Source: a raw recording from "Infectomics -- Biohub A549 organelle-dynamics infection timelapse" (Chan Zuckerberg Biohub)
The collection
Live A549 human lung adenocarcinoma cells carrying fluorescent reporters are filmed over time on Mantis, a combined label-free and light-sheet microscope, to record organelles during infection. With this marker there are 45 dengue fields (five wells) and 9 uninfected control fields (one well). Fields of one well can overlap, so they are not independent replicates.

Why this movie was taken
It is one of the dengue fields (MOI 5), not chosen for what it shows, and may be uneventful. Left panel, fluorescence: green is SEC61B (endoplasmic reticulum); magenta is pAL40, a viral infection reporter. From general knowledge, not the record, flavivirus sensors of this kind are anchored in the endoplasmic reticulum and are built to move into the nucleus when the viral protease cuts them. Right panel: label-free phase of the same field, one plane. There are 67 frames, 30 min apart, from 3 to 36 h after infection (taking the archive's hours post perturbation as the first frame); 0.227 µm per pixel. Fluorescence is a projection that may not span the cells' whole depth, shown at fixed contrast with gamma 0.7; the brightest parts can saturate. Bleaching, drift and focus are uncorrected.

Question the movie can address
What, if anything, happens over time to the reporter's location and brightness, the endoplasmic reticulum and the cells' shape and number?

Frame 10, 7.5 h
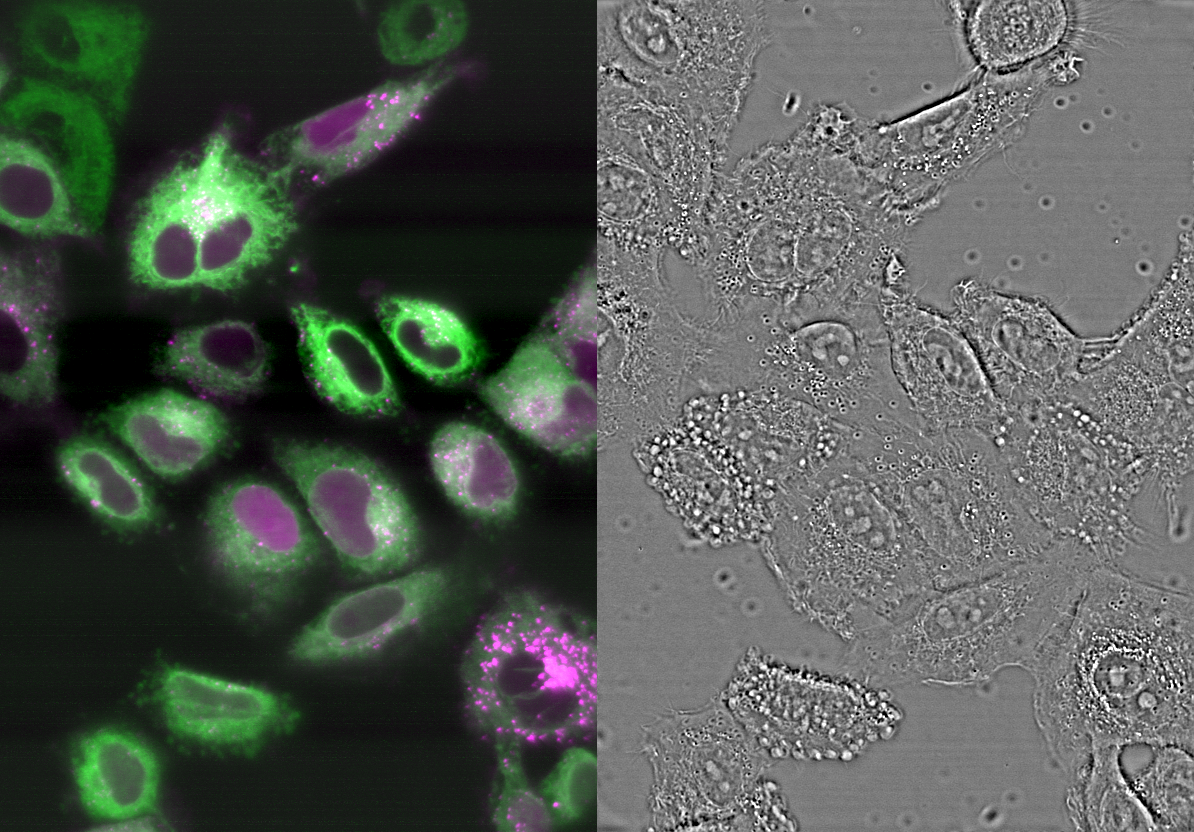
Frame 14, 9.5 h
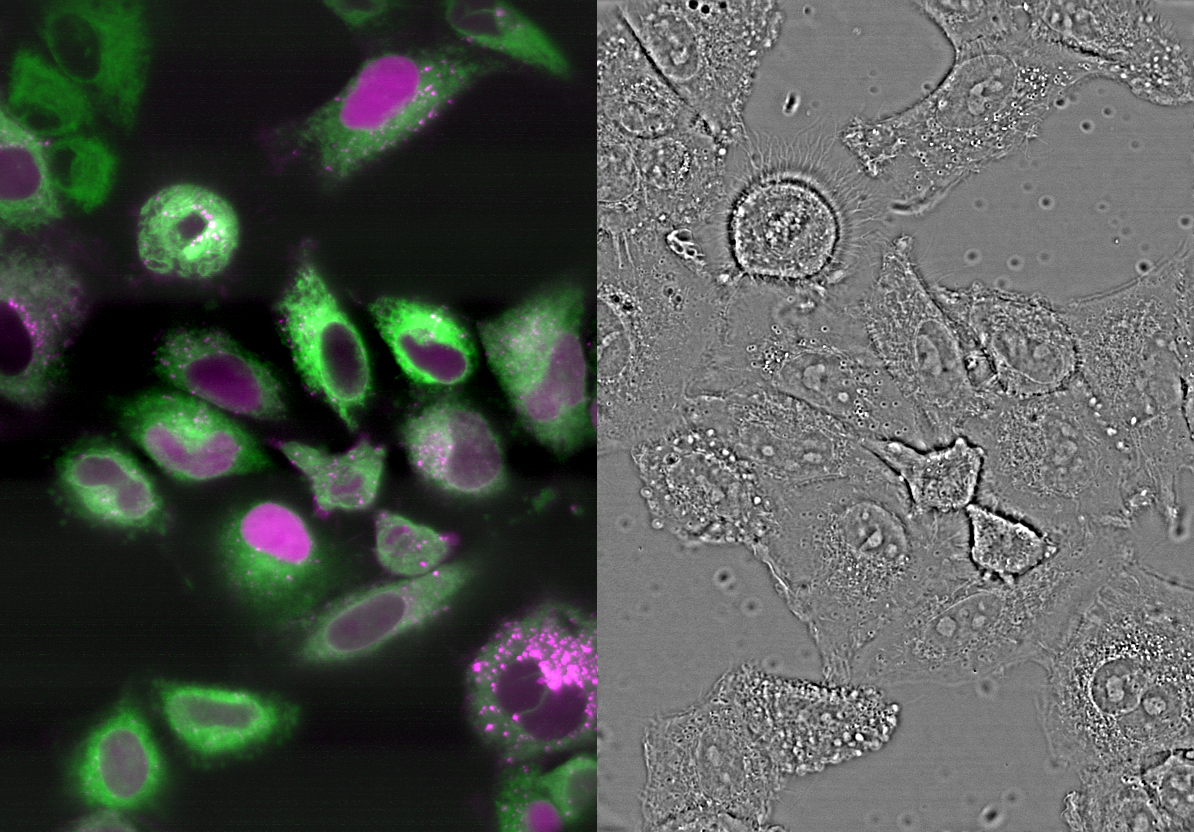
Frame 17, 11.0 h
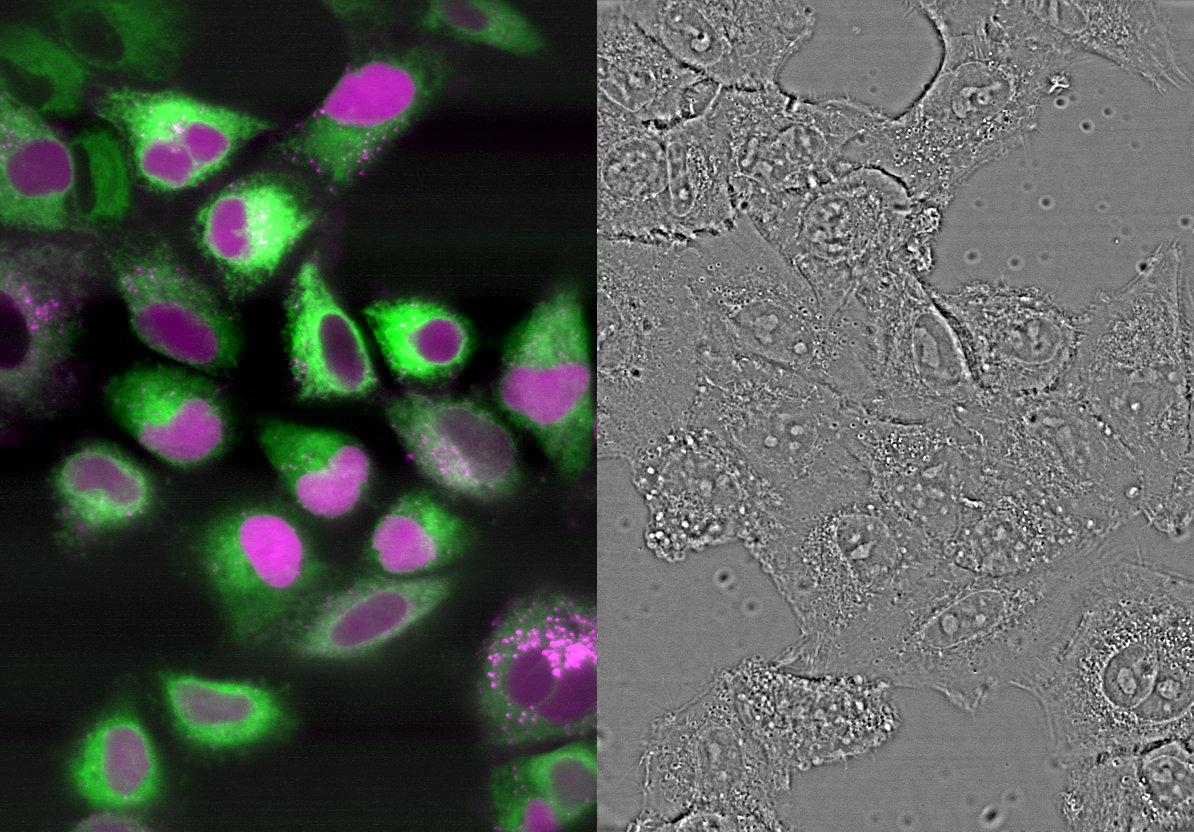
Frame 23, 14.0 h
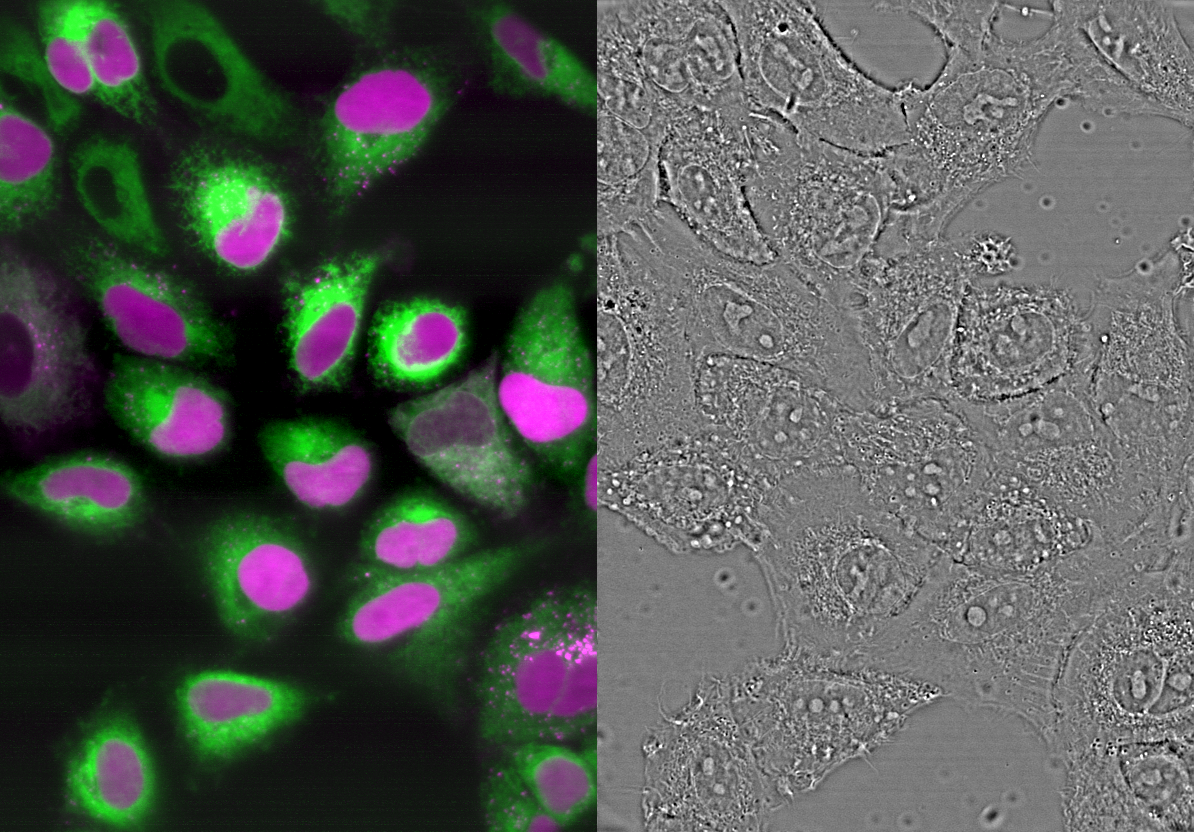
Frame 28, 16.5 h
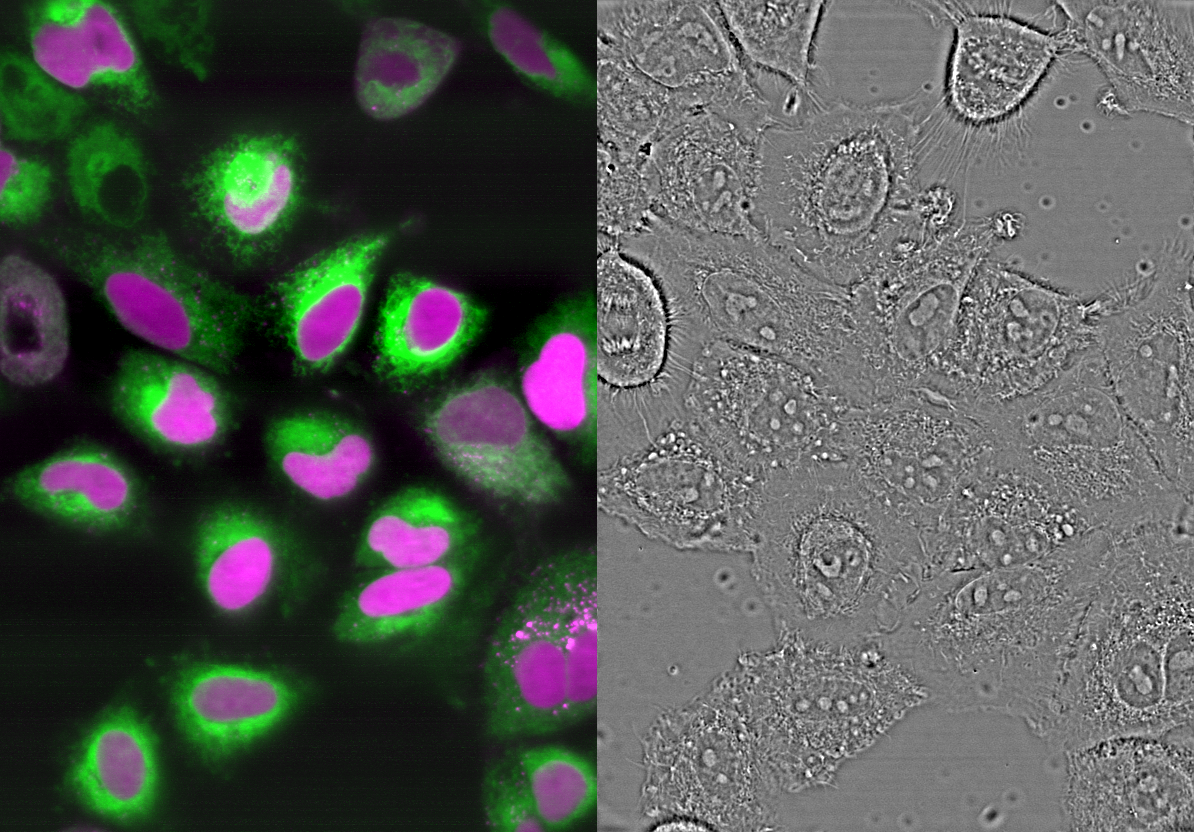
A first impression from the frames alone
Order of death does not follow order of reporter activation. Seen: the two earliest responders (from about 6 h and by 9.5 h) leave daughters that are still attached with nuclear reporter at 36 h. The slow responder, the last clear cell to fill (about 16-19 h), gives a daughter that is the first to die, at 29-29.5 h. Inference: if activation reports viral protease, time since activation does not by itself set time to death here. Cell-cycle history, virus load, innate signalling or recent mitosis may matter more, since that cell died about 4 h after division. The lineages are few and one death is cut by the edge, so this could be chance.

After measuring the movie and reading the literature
Late-signalling infected cell died first, few deaths
In one film of dengue-infected lung cells, the first of eight deaths seen, by only half an hour, was a daughter of the last cell clearly to switch on the infection signal, while daughters of the two earliest cells were alive at the end; this is one family, and too few deaths were timed to say whether signal timing matters.

The test this idea needs, survival against onset with wells as units and families as clusters, was not run, and neither were control deaths counted. The general claim therefore stays open.

What is seen: the described field is as reported. The first responder fills at 7.5 h and the second at 9 h; both divide and their daughters have reporter-filled nuclei at 36 h. The slow responder fills at 17.5 h, divides at 25 h, and one of its two daughters rounds at 29.0 h and has burst by 29.5 h. It is the first of 8 deaths found, but two others come at 30.0 h, one frame later, and all three are edge-cut. Its sister cell is alive at 36 h.

The slow cell arose from a division at about 6 h. As tracked, its sister filled at 10 h and died at the edge at 31.5 h. This hints at a lineage effect, but it is one family beside another edge cell.

Evidence against: among 5 traceable deaths here the onset-death correlation is -0.67 (p 0.22) or +0.10 (p 0.87) by threshold. In three other wells 7 of 7 usable deaths were of cells filling at 7.5-12 h, at or before the survivor median, with rho +0.60 (p 0.16) or +0.31 (p 0.50). Pooled, n 12, rho is +0.45 (p 0.14) or +0.30 (p 0.34). The trend elsewhere is thus the conventional one, though two B2 deaths were untraceable, one perhaps a late responder, and earlier debris and reporter-dark deaths in B2 and A3 were unscored. Recent mitosis is a weak alternative: 3 timed deaths came at about 4, 8.5 and 9 h after division, with the other daughter alive each time. Cause is untested.

Could the display produce it? All 67 frames were kept, and bursting is seen in both projection and phase, so death is real. The projection lays bright ER over nuclei and can delay apparent onset; gamma and saturation (about 0.2-1.1% of magenta pixels) make brightness unsafe, so only timing was used. Cropping at the edge and the stop at 36 h hide deaths, and could change which was first.

Best reading (inference, about 65%): a broad, censored delay, with one late lineage supplying the first death by chance. The nearest paper opened, PMC5850402, timed translocation and death per A549 cell with Zika: over half died within 16 h, about 80% by 40 h. What remains new is one dengue family.

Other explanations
1) Earlier activation does bring earlier death on average and this lineage is an exception. For: 7 of 7 usable deaths in B2, A3, B4 lie at or before the survivor median; B4 Mann-Whitney p 0.058 (B2 0.24, A3 0.32); pooled rho +0.45, p 0.14 at N/C 1.5, +0.30, p 0.34 at N/C 3. Against: none significant, onsets depend on threshold, sister nuclei are not independent, and deaths left out include a possible late responder. 45%, compatible with the best explanation. 2) Recent mitosis sets death. For: the slow daughter died 4-4.5 h after division. Against: the two other deaths after a division I could time came about 8.5 and 9 h after it, and in all 3 families the other daughter was alive when its sister died; many divided cells survive. Not tested statistically. 12%. 3) Reporter onset is a poor proxy for infection time (reporter level, threshold, infection from a neighbour). For: slow cell and its sister, from a division at about 6 h, fill about 7.5 h apart; N/C threshold moves onsets by up to 11 h in the SEC61B-bright cell. Against: reporter is visible and cytoplasmic in the slow cell until ~16 h, so the delay is not simple dimness. Infection time itself cannot be seen. 35%, compatible with the best explanation. 4) Edge exit mistaken for death. Against: rounded body and blebbed debris remain at the edge in both channels. 3%. 5) Phototoxic or unrelated death: control deaths not counted, debris near reporter-dark cells seen; not excluded, 15%.

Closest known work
PMC5850402 (passages opened) is nearest: A549 cells with a protease-released NLS-GFP sensor, Zika virus; each cell's nuclear translocation and death were timed. Over half died within 16 h of translocation, about 80% by 40 h; cells without translocation mostly survived. Same: cell line, sensor principle, per-cell delay to death. Differs: Zika, not dengue; the passages read do not test order of onset against order of death or follow daughters. Left as new: one dengue family in which a late activator's daughter died first. PMC9640912 (passages opened): ER-anchored dengue sensor in U2OS, translocation from ~8 h, half-maximum ~14 h; no death timing in the passages read. PMC8100109 (passages opened): single-cell poliovirus, distributions of infection midpoint and lysis time and, in its Fig. S1 (not seen), their relationships. PMC11347022 (abstract only): vaccinia, variable start times influenced by MOI. PMC7349056 (abstract opening only): in A549, RIG-I loss increases Zika-induced death; a possible host factor, not tested here.

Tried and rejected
Automatic track ends as deaths: rejected, most were divisions, merges or tracking loss (a check montages), so deaths were confirmed by eye in both channels. Onset at N/C 3 is unreliable for SEC61B-bright or overlapping nuclei. Left out of the correlations because onset was not traceable: left-edge cell, granule-rich cell, spindle-cell daughter (seed failed), B2 deaths at 24.5 h (threshold met at frame 1, probably by puncta; N/C 3 at 10.0 h) and 29.0 h (truncated track, apparent 19.5 h). Death time of the third B4 cell entered as 31.5 h; the later montage puts it at 31.0 h; rank unchanged. Not run: survival model across wells, control death count, well A4 and other control fields.

